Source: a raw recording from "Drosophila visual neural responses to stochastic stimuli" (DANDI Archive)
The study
The authors alter ion channel expression in single cell types of the fly motion-detection circuit and ask how the timing of excitatory and inhibitory inputs relates to speed tuning. T4 (light edges) and T5 (dark edges) are direction-selective; the amacrine cell CT1 is one inhibitory input to T4.

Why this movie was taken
It is one of many recordings for comparing manipulated flies with controls. By its label, this is a genetic control: CT1 driver, no manipulation. The optic lobe of a living female Drosophila is imaged by two-photon microscopy (930 nm), with GCaMP6f (brighter when calcium rises) in T4 and T5. Left: fluorescence, fixed contrast. Right: dF/F against each pixel's 25th percentile, black -29.6% to white +476.4%. The clip covers 0 to 59.69 s, 195 frames of 4 averaged raw frames (about 0.31 s each, assuming 13 Hz; the series header says 3 Hz). It is only the first 780 of 12762 raw frames. The session included random gratings, but stimulus times are not stored. Stray stimulus light may give stripes or flicker. Motion correction can leave jumps and black margins; 17 raw frames were shifted back. Scale and orientation are unknown.

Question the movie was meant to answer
When and where, if at all, does calcium change in T4 and T5 neurons of this control fly during the visual-stimulus session?

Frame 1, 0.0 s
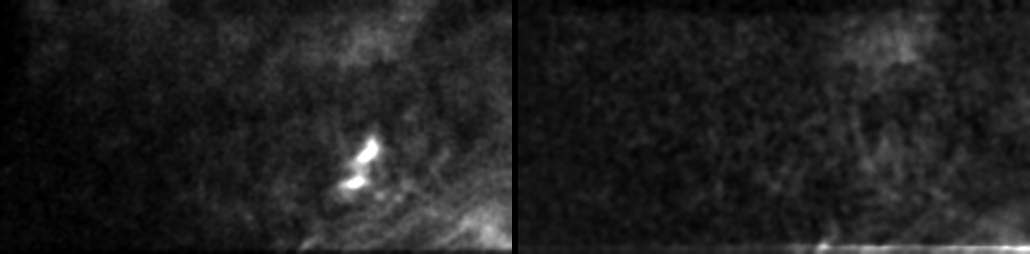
T4 and T5 neurons are the first direction-selective cells of the fly's ON and OFF motion pathways. From other work, T4 dendrites sample columns in medulla layer 10 and T5 dendrites sample the first lobula layer, and both send axons to the lobula plate, where four layers represent four directions. Each cell compares inputs from neighbouring points in visual space. For T4, fast excitation from Mi1 and Tm3 meets inhibition from cells including Mi4, C3 and the GABAergic amacrine cell CT1, and the relative timing of these inputs is thought to help set the preferred speed. This control keeps CT1 unmanipulated, so the gratings should probe normal tuning.

At the start most of the labelled tissue is near its resting calcium level. GCaMP6f faintly outlines diffuse neuropil and, in the opposite corner, streaky bundles that are probably neurites. The two brilliant spots between them barely register in dF/F, so they probably reflect dense or strongly expressing structures rather than a burst of activity. Only the diffuse neuropil patch stands modestly above baseline, suggesting mild activity already under way; whether a stimulus drives it cannot be told. The bright strip along the field's edge is probably a motion-correction artefact, not calcium.

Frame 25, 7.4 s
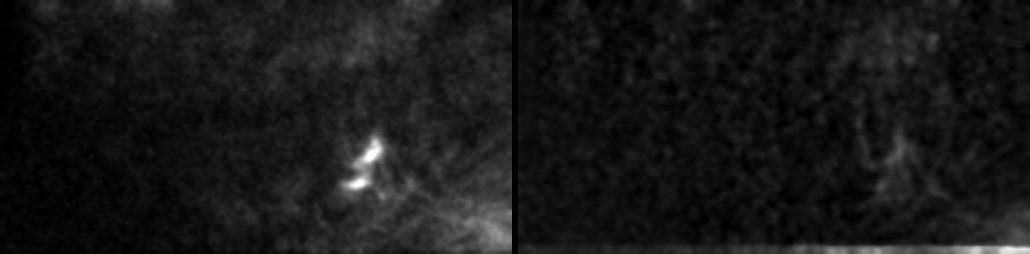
The diffuse neuropil loses its mild signal slowly over these seconds, and only one small T4/T5 process shows a brief, strong transient. This compact streak, on the side of the brilliant structures away from the streaky bundle, exceeds 200% dF/F at 0.3 to 0.6 s and has returned to its starting level by 1.2 s. A short burst of calcium entry in one terminal or dendrite would look like this. The neuropil instead fades steadily, losing about a quarter of its brightness by 7.4 s, while the bundle and brilliant structures lose about a fifth. A decline so slow and so widely shared points more to drifting focus or bleaching than to the end of synaptic drive.

Thin processes running from this neuropil toward the two bright structures stand out until 4.9 s, then mostly fade; at 7.4 s a branched tuft beside the bright structures stands out instead. Calcium in a few neurites could do this, but different fine processes becoming sharp in turn, while the bright structures slightly change outline, suggests that brain movement is probably carrying other neurites through the thin optical section. The bright structures still barely register in dF/F, so a stable, strong label remains likelier than a burst.

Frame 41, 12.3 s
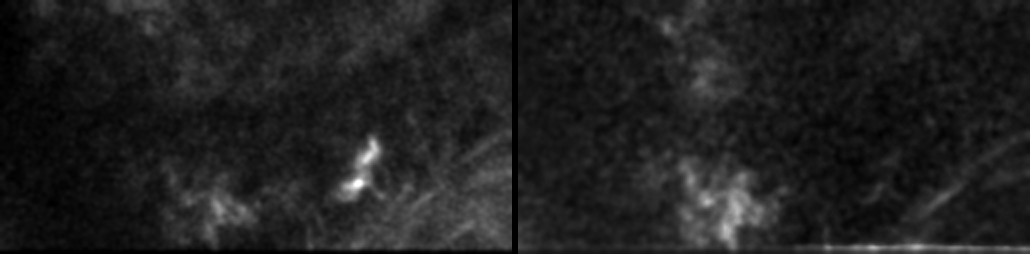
A wave of calcium enters the T4/T5 neuropil, the first strong activity of the clip. A faint haze in the tissue farthest from the brilliant structures at 11.7 s gives way by 12.0 s to a branched, clumpy patch, and by 12.3 s the strongest signal lies in clumps closer to those structures, in both raw fluorescence and dF/F. A second, weaker patch apart from it moves the same way. Recruitment of new processes every 0.3 s suits GCaMP6f reporting depolarisation and calcium entry. The brilliant structures barely shift over these steps, which argues against a sideways jump, although movement in depth cannot be excluded.

The previously active diffuse neuropil has meanwhile faded, so activity is local rather than field-wide. A light or dark edge crossing the view could excite successive columns in this way, but without stimulus times spontaneous activity remains possible, and T4 cannot be told from T5.

Near the streaky bundle, one thin neurite stands out from 9.8 to 11.4 s, then a longer one by 12.3 s. Calcium in successive neurites is possible, but slow drift through the optical section could also reveal them.

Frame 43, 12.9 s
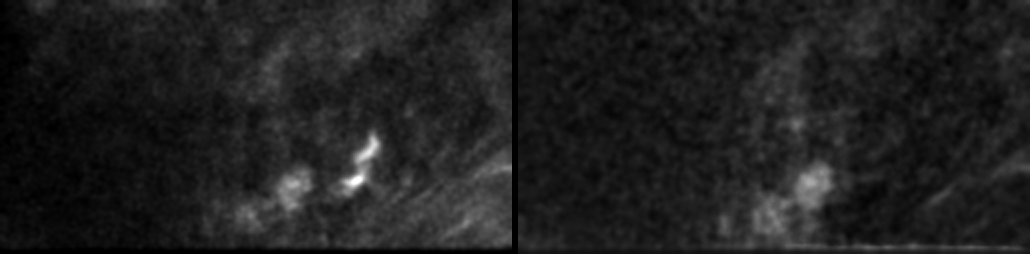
Calcium activity is sweeping through the T4/T5 neuropil rather than rising and falling in one place. The processes that lit up at 12.3 s are already fading by 12.6 s, as neighbours nearer the brilliant structures reach the strongest dF/F so far. By 12.9 s the signal has weakened and is concentrated in a compact cluster still closer to those structures. The separate, weaker patch shifts the same way, brightening at 12.6 s and then becoming diffuse.

Because the optic lobe is retinotopic, a light or dark edge crossing the fly's view would excite successive columns in this way, with each cell's calcium falling once the edge has passed. Parallel shifts in two patches could reflect one stimulus mapped in two layers or neuropils. The brilliant structures hardly move, so sideways brain motion cannot explain the sweep, though movement in depth could contribute to the fast fading. A visual drive now looks likelier than unrelated spontaneous activity, but its timing and direction remain unknown.

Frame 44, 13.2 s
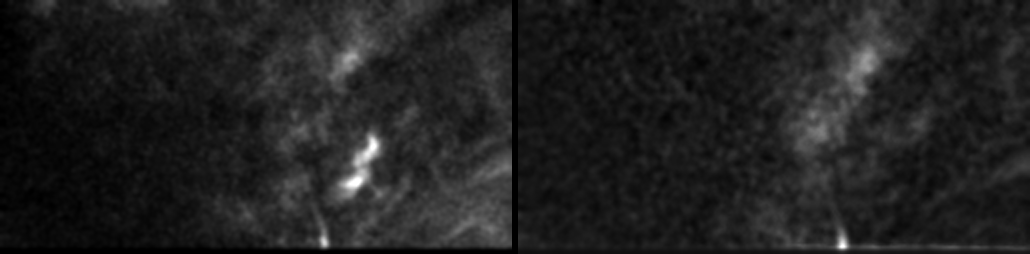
The calcium wave moves on into T4/T5 processes alongside the brilliant structures while the tissue behind it falls quiet. The compact cluster of 12.9 s loses about two thirds of its signal in one step as patchy activity rises next to it. Its companion group, weak at 12.9 s, advances in the same direction and is now the stronger of the two, forming a broad band beyond the brilliant structures that is brightest at its leading end.

Both groups therefore continue the sweep, as a moving edge reaching the next columns would produce. The cluster's loss is compatible with its input ending, because GCaMP6f releases calcium at 1 to 5 per second near room temperature in other work (PMC5138832), a half-time of about 0.14 to 0.7 s.

A thin neurite ending in a very bright spot now appears at the field's edge as one in the streaky bundle dims. A calcium burst is possible, but tissue shifting in depth could explain both, and some of the cluster's loss, even though the brilliant structures stay nearly in place.

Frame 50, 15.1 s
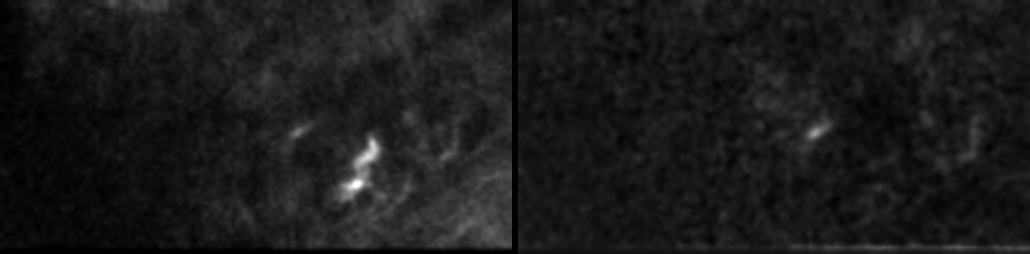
The wave of T4/T5 activity passes the brilliant structures and leaves the imaged columns, with one small process staying bright. At 13.5 s the first group's signal has reached a compact streak on the near side of those structures and a clump on their far side, toward the streaky bundle, while the second group's band has also moved on. By 13.8 s the clump is fading and a tuft at the field's edge marks the second group's last site, and by 14.2 s little remains. The front has crossed the imaged tissue in about 2 s, with each site falling behind it. Other control flies in this dataset show a wave at nearly the same second and in the same direction, which brain movement would not reproduce. A moving edge is therefore the probable drive; another laboratory, for example, begins T4/T5 recordings with light and dark edges (PMC13211874).

The streak holds much of its dF/F through 15.1 s, longer than a brief GCaMP6f transient should last. Sustained input to one terminal or dendrite could do this, but so could a well-labelled process now lying in the optical section. The field-edge neurite vanishes by 13.8 s, a curved one beside the brilliant structures fades, and another thin process appears toward the bundle at 15.1 s, so movement in depth is probably substantial too.

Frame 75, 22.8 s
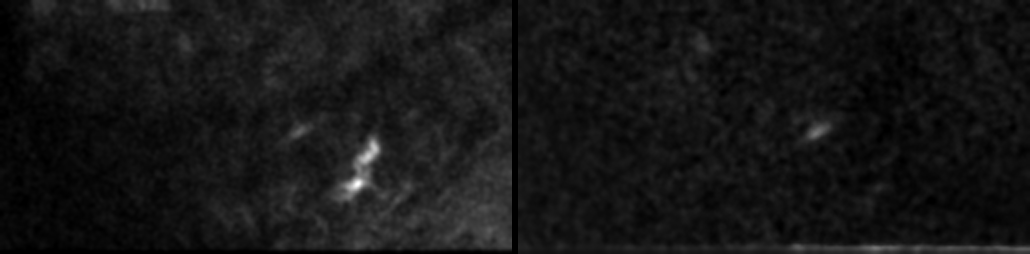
Movement of the living brain, more than neural activity, probably drives most of this episode, which ends with the T4/T5 tissue back near baseline. Long neurites along the streaky bundle stand out from 16.3 s and peak at 17.5 s, when a wide blank margin shows that motion correction made a large shift. Meanwhile the small persistent streak dims, then regains its dF/F by 21.5 s as those neurites fade. This opposite behaviour suggests tissue moving through the focal plane and returning, so the streak's dimming need not be a calcium fall.

The best candidate for calcium is a clumpy neuropil patch far from the bundle, which appears by 19.1 s, strengthens at 20.3 s and weakens by 21.5 s. Brief excitation of a few T4/T5 processes could do this. However, a round spot beside the bundle and a thin neurite on the opposite side of the brilliant structures appear over similar seconds, so residual depth movement remains possible. No orderly sweep links these sites, so a visual drive is not evident here.

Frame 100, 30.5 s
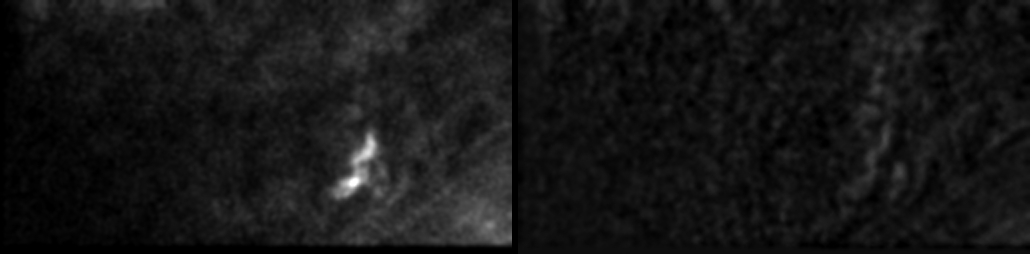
A second, weaker calcium wave crosses the T4/T5 neuropil in the same direction as the one at 12 s. A faint arc in the tissue farthest from the brilliant structures, at 23.4 to 24.0 s, gives way to a clumpy patch by 24.3 s. The signal then steps toward those structures, reaching clumps beside them at 24.9 to 25.2 s and a band on their other side, toward the streaky bundle, by 25.8 s. It uses much the same strip of neuropil as the first wave, while the second group joins only faintly. A second edge moving the same way through the fly's view would produce this; if its polarity were opposite, a smaller T4 or T5 share in this plane could explain the weakness, though that is a guess. Other control flies show a weaker second wave at nearly the same time, which favours visual drive.

The focal plane also shifts here. The small streak that has stood out on and off since 13.5 s is bright at 24.0 s and lost by 24.9 s, while the brilliant structures brighten and change outline. From 26.5 s they carry a thin dF/F trace, more like refocusing than a burst. Weakly raised neuropil beyond them persists, and by 30.5 s a faint chain of processes links the two, recalling the opening seconds, so the brain may be settling near its earlier depth.

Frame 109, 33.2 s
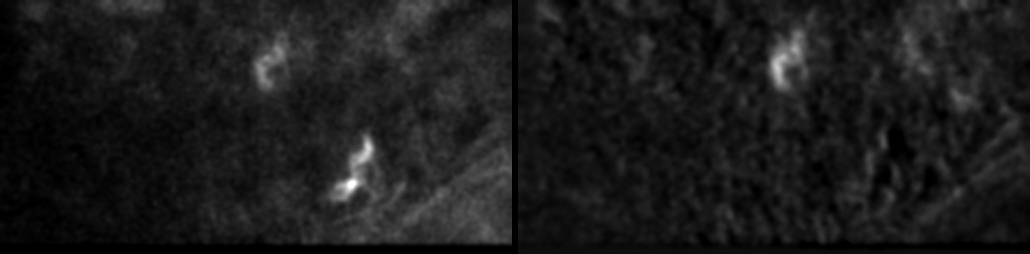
A group of T4/T5 processes abruptly raises its calcium, the strongest signal since the first wave. A clumpy, hook-shaped patch of neuropil well away from the brilliant structures sits at baseline through 32.6 s, is visible by 32.9 s and stands out in both raw fluorescence and dF/F by 33.2 s. Weaker patches brighten nearer the streaky bundle, so activity is local but not confined to one site. Columns excited together by a moving edge or grating could produce this; spontaneous activity remains possible.

Movement in depth is a serious rival. Before the rise, the faint chain of processes toward the brilliant structures fades, and a neurite along the bundle stands out from 32.3 s, then gives way to several thinner strands at 33.2 s. Tissue beside the brilliant structures also drops below baseline, although they keep their place and shape. The hook barely responded during the waves near 12 and 24 s, so this is not a simple repeat of them; a stimulus with another direction or position could recruit it, or a new depth could expose it. Whether the patch spreads or simply fades should help separate them.

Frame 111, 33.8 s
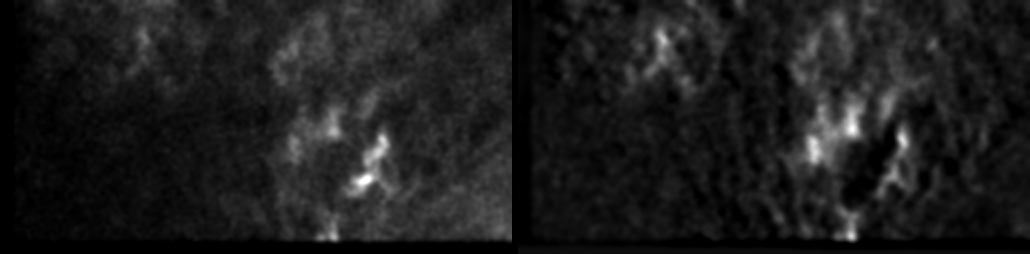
A new wave enters the T4/T5 neuropil from the streaky-bundle side, while the hook-shaped patch dims separately. By 33.5 s a broad, diffuse band and a small spot rise on the bundle side of the hook and just beyond the brilliant structures. By 33.8 s the front has moved to strong clumps alongside those structures, in raw fluorescence and dF/F, while a separate branched patch on the hook's far side also brightens. The hook remains faintly visible, so the clumps are not that patch displaced.

This travel is opposite to that near 12 and 24 s, when activity began far from the brilliant structures and approached them. An edge now moving the other way through the fly's view would excite columns in this reversed order. The brilliant structures blur, then settle sideways, so the paired bright and dark dF/F along them is displacement, not calcium, and a tuft appears at the field's edge. Movement therefore contributes, but one small shift cannot account for a front that reverses the earlier order.

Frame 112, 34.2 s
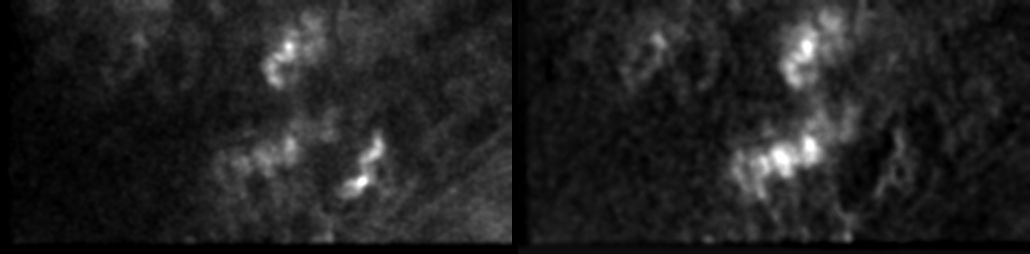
Two separate groups of T4/T5 processes now show strong calcium signals together. Nearer the brilliant structures, the front passes from the clumps seen at 33.8 s to a row extending farther away from those structures, while the clumps closest to them dim. In the second group, the hook-shaped patch, faint at 33.8 s, regains high raw fluorescence and dF/F in one step. The broad band lay on its bundle side at 33.5 s, so the hook's return probably marks the second group's front arriving there, after an earlier and separate activation at 33.2 s. The branched patch on the hook's far side weakens.

One edge mapped onto two retinotopic layers or neuropils would carry both fronts the same way. The row reaches much farther than the brilliant structures' slight sideways shift, so sideways motion alone cannot explain it. However, the field-edge tuft fades and the streaky bundle's strands sharpen, so tissue returning through the focal plane could account for part of both rises. A calcium response is likely, with a moving edge its most natural cause.

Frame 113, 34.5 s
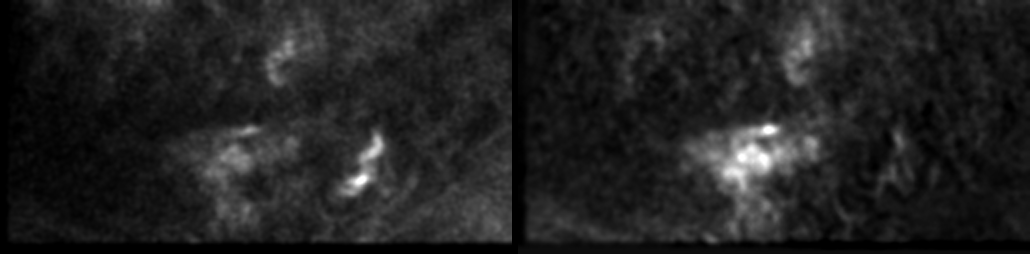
Activity in the T4/T5 neuropil moves farther from the brilliant structures while the other active group declines. The row of clumps from 34.2 s loses its nearer members, and a broad, diffuse patch rises in raw fluorescence and dF/F around and beyond its far end, with several strong foci and a compact streak along one margin. The hook-shaped patch dims but keeps its shape, a fall that GCaMP6f decay could partly explain.

An edge or grating reaching new columns could recruit this tissue as earlier ones lose drive. The order reverses that of 12.0 to 13.5 s, and the nearer row occupies a strip beside the one that carried the waves near 12 and 24 s, with little overlap. From other work, T4 and T5 axon terminals preferring the four directions lie in four adjacent lobula plate layers (PMC5047565). Opposite sweeps in neighbouring strips are therefore probably two of those layers, although a change of depth could also displace active tissue. The streak here lies well away from the one that outlasted the first wave. The field-edge tuft and some bundle strands fade together, so some movement in depth continues.

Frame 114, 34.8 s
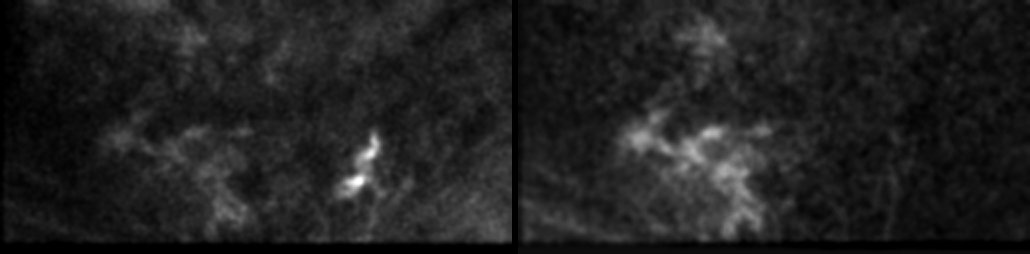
The wave of activity in the T4/T5 neuropil spreads farther from the brilliant structures, and its peak weakens. The strongest foci of 34.5 s lose much of their dF/F, while a branching network extends beyond them to a newly bright far tip in both raw fluorescence and dF/F. The hook-shaped patch nearly disappears as a diffuse patch rises on its far side, so both active groups shift in the same direction.

An edge or grating crossing the fly's view could recruit successive columns in two retinotopic layers or neuropils, giving this parallel advance since 34.2 s. The brilliant structures keep their place and the old streak remains faintly where it was while another brightens farther along, so sideways motion cannot account for it. Sites in this wave typically keep about half their signal one step after their peak, which GCaMP6f can follow once drive ends. This strengthens the case for visual drive, although thin neurites appearing beside the brilliant structures show that movement in depth still contributes.

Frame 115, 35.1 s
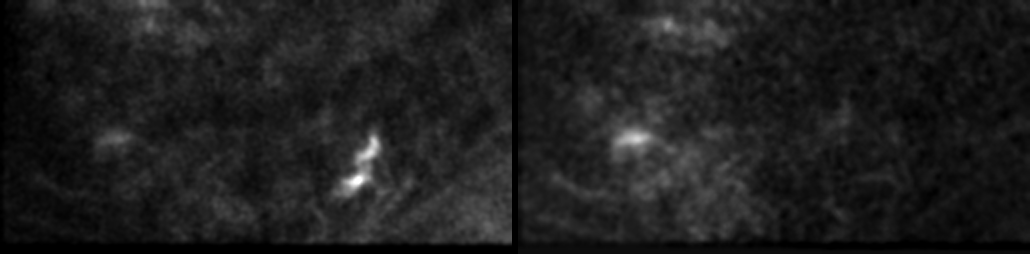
The T4/T5 wave nears its end, with the strongest calcium signal at its leading edge. The branching network seen at 34.8 s drops to a diffuse haze, roughly halving the group's summed dF/F, while the far tip sharpens into one compact bright process in both raw fluorescence and dF/F. The second group also moves on, with its patch fading as a band farther from the brilliant structures brightens near the field's edge.

Both groups therefore keep advancing in the same direction, as expected if an edge or grating has left the earlier columns and reached some of the last ones in view. The brilliant structures hardly move, so sideways motion cannot explain this. Halving in about 0.3 s is within what GCaMP6f can show once drive stops. The thin neurites beside the brilliant structures fade as a curved one sharpens beyond the tip, so a change of depth may have removed some of the signal. The first wave likewise ended with a compact process bright, but at the opposite end of its path.

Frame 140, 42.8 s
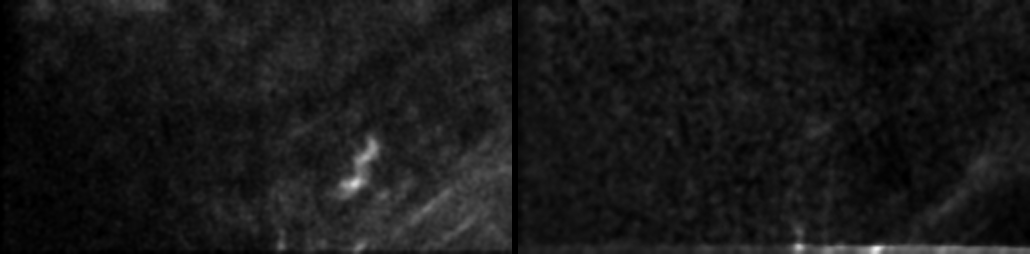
The T4/T5 population finishes the wave and then stays near baseline. The first group is almost silent by 35.4 s, and unlike the streak of 13.5 to 15.1 s, its leading compact process does not persist. The second group goes further: a small patch still farther from the brilliant structures appears at 35.4 s, is brightest at 35.7 s and is gone by 36.6 s, probably the last columns recruited. Loss within about a second suits GCaMP6f clearing once drive stops.

What changes next is probably mostly tissue movement. A thin neurite enters at the field's edge from 36.9 s, appears as a forked pair by 40.3 s, then fades as a strand of the streaky bundle brightens at 41.5 s and dims again. Calcium in these neurites is possible, but the bright edge strip at 42.8 s marks a motion-correction shift. Since this movement lights neurites without rekindling the neuropil, it favours real calcium activity in the 33.2 to 35.7 s wave.

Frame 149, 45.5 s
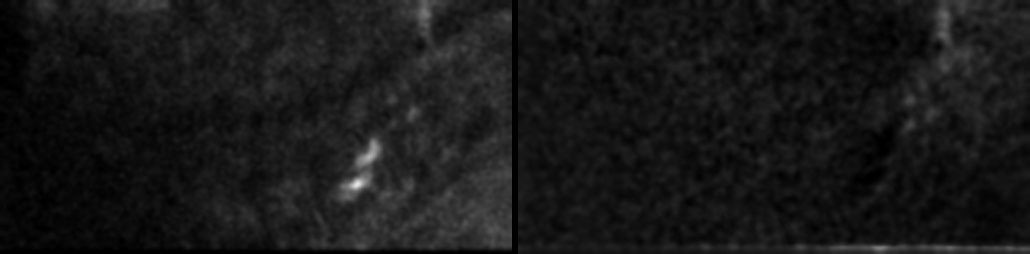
The T4/T5 neuropil stays near baseline until the last step, when a modest signal appears at its streaky-bundle side. By 45.5 s a tuft stands out at the field's edge, with hazy tissue below it and a loose chain of small spots leading toward the brilliant structures, in both raw fluorescence and dF/F. None of this was clear at 44.9 s. These sites lie where the 33.5 s wave entered and near the tuft where the first wave ended at 13.8 s, so they are probably the first columns of a new response rather than random neurites. The rise is still far below that of the 33.2 to 35.1 s wave, and one step cannot show its direction.

A change of depth contributes. A curved neurite between the brilliant structures and the streaky bundle appears by 43.7 s, is clearest at 44.3 s and is gone as the tuft arrives, while the bundle's strands blur into diffuse fluorescence. Different processes entering the optical section could therefore supply part of the signal, so calcium is likely here but not certain.

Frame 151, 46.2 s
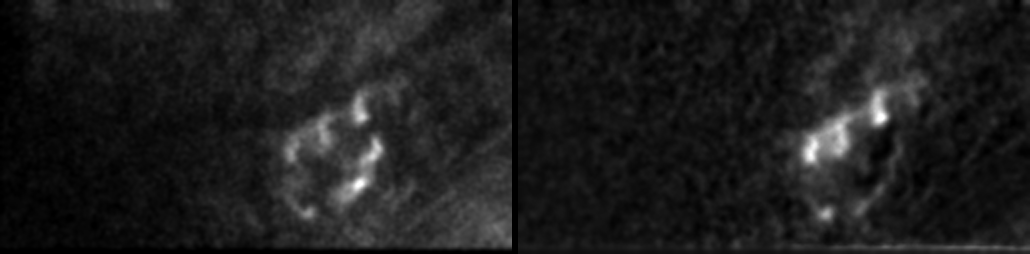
A calcium wave now sweeps through a row of T4/T5 processes facing the brilliant structures, the strongest event since 33.2 to 35.1 s. The first clumps rise by 45.8 s, starting near the chain seen at 45.5 s. By 46.2 s those at that end have dimmed, while the far end brightens sharply in raw fluorescence and dF/F and a separate spot continues the arc. The middle clumps brighten without changing place, so activity is recruiting neighbours rather than one patch sliding. A weaker, diffuse band beyond the row extends in the same direction.

The front travels from the bundle side outward, as at 33.5 to 35.1 s, and through much the same strip of neuropil, so the same direction-preferring T4/T5 set is probably responding again. An edge or grating crossing successive columns could drive both groups in parallel. Movement still contributes: the field-edge tuft vanishes, bundle strands sharpen, and paired bright and dark dF/F along the brilliant structures marks a slight displacement. Other control flies show outward waves at nearly these seconds, so visual drive is very likely, though the stimulus itself is not recorded here.

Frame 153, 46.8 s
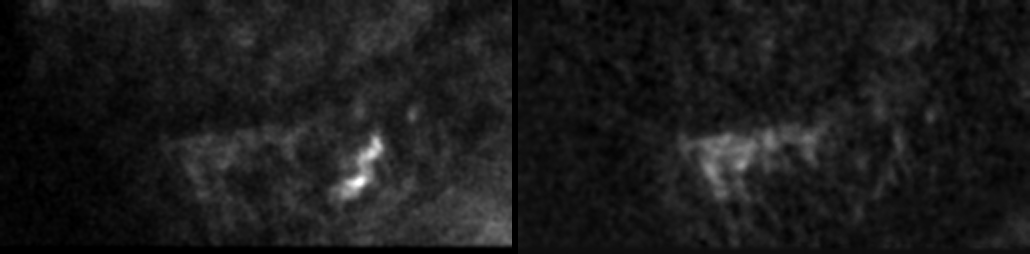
The calcium wave keeps travelling through the T4/T5 neuropil, away from the brilliant structures, and weakens as it goes. By 46.5 s the leading clump of 46.2 s is still in place and is now the strongest signal, while a ring of new processes lights up beyond it. By 46.8 s that clump is faint in turn, and a dim, fan-shaped network has appeared farther out in both raw fluorescence and dF/F. The front advances by a similar distance in each step, so neighbours are recruited in sequence and older sites decay where they stand.

An edge or grating crossing the fly's view at steady speed would excite retinotopic columns this way, and the direction matches the 34.2 to 35.1 s wave. This strengthens the case for visual drive, although a tilted layer moving through the focal plane could look similar. Some movement is likely, since fine neurites appear below the front and the brilliant structures sharpen. The second, diffuse band fades without clearly advancing, so parallel activity is less evident than before.

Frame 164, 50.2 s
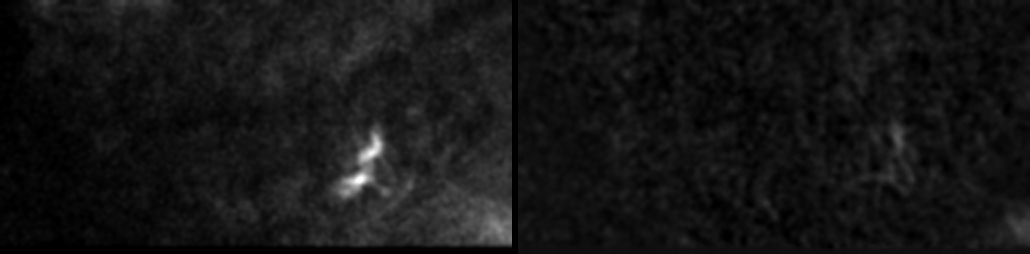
The T4/T5 calcium wave reaches its last visible sites and dies out, leaving the neuropil near baseline. By 47.4 s the fan-shaped network has almost vanished, while a faint patch with one brighter spot appears still farther from the brilliant structures. A second weak patch rises near the field's edge, so the other active group may have advanced too, making activity more parallel than I judged at 46.8 s. Both patches are gone by 48.0 s. This ending resembles 35.1 to 37.5 s and would suit a moving edge or grating leaving the imaged columns, with GCaMP6f clearing behind it. The repeat modestly favours visual drive, though without stimulus times it stays unproven.

A round spot between the brilliant structures and the streaky bundle strengthens from 48.0 to 48.9 s and is gone by 50.2 s. Calcium in one process is possible, but thin neurites beside the brilliant structures rearrange meanwhile, so slow movement in depth is at least as likely.

